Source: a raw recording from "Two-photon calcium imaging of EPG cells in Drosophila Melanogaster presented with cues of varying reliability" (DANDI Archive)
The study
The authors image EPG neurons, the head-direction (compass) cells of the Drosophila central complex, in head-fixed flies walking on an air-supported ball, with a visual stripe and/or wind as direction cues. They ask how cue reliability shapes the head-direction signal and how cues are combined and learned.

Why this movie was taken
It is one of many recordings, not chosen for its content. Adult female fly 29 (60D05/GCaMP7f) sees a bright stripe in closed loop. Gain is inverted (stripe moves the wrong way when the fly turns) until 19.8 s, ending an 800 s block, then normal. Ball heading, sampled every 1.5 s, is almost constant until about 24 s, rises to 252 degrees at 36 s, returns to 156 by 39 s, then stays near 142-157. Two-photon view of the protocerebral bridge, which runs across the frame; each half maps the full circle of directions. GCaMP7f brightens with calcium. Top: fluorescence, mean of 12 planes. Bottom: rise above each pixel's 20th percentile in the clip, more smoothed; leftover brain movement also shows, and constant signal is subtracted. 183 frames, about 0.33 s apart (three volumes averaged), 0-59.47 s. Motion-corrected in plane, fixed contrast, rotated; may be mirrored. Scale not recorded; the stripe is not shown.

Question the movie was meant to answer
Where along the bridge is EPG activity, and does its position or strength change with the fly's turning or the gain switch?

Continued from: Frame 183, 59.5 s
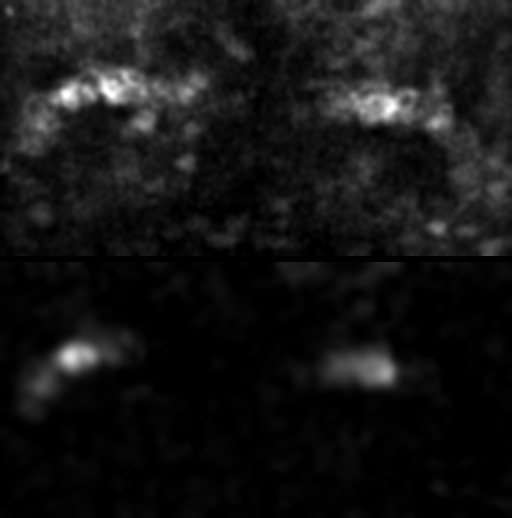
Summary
EPG neurons carry the fly's heading as one activity bump, copied in both halves of the protocerebral bridge. From other work, recurrent excitation and broad inhibition sustain the bump, PEN neurons move it during turns (PMC5440168), and visual ring neurons anchor it to the stripe. GCaMP7f showed two matched blocks of active glomeruli throughout. The bump weakened until about 5 s, then stayed steady through the gain switch at 19.8 s. It brightened from 21.6 s, leaned about 20 degrees, and stepped about one glomerulus at 25.2 s as the fly began turning. It then stopped following: it broadened and slipped back to its old position by 30.7 s while the ball kept turning. After flickers at the new heading at 33.3 and 35.3 s, it swung two or three glomeruli at 35.6 s, moved a little farther by 36.3 s, and eased back from 37.6 s. It held its new heading, weakening by about half from 38 s, to 59.5 s. Both copies generally shifted the same way, so these are mostly movements of one heading estimate.

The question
Partly answered. At 0 s, EPG activity lies toward the midline in one half of the bridge and farther out in the other. By 35.6 s these positions have exchanged: outermost glomeruli are active in the first half and midline-side ones in the second. Position does follow turning in the end: the ball finishes about 150 degrees from its start, and the bump about 90-130 degrees from its own. In another fly of this dataset, rising ball heading moves the bump the same way along the bridge. Tracking on the way was poor: from 25.5 to 35.3 s the ball turned well over 100 degrees while the bump stayed within about a glomerulus of its start. Strength rose at 21.6, 37.3-37.6 and 44.1 s, each time with some ball movement, and fell when the fly was still. Nothing changed at 19.8 s, but a nearly still fly barely tests gain. With no stripe trace, cue dominance remains unresolved.

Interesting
1. The bump was held and then caught up. Between 25.5 and 35.3 s it hardly moved, although normal gain should make stripe and self-motion agree; at 35.6 s it moved about 100-140 degrees in a third of a second, more than the 68 degrees the ball turned around then. A stripe mapping shaped by 800 s of inverted gain may have held it back; in a model, reversing self-motion integration itself takes many hours (PMC9286743), so a changed stripe mapping is the easier guess. Sure of the mismatch, unsure of the cause. Continuous ball and stripe traces would test this.

2. The bump ended near the fly's net turn without tracking each step. Adding up turns alone would have kept the missed rotation as an error, so a landmark, probably the stripe, may have re-anchored it. Moderately sure: the final position carries an uncertainty of about one glomerulus. Repeating the switch in darkness would show whether the catch-up needs the stripe.

3. EPG calcium fell whenever ball heading was constant (0-5 s, 39-43 s, 46-50 s) and rose with even small movements: 3-4 degrees near 21.6 s, 15 degrees near 44.1 s. In other flies bump amplitude is higher at higher rotational speed (PMC9729112). Fairly sure of the changes; walking or arousal could be the true driver. Compare calcium with forward and rotational speed, using a calcium-insensitive marker to exclude movement in depth.

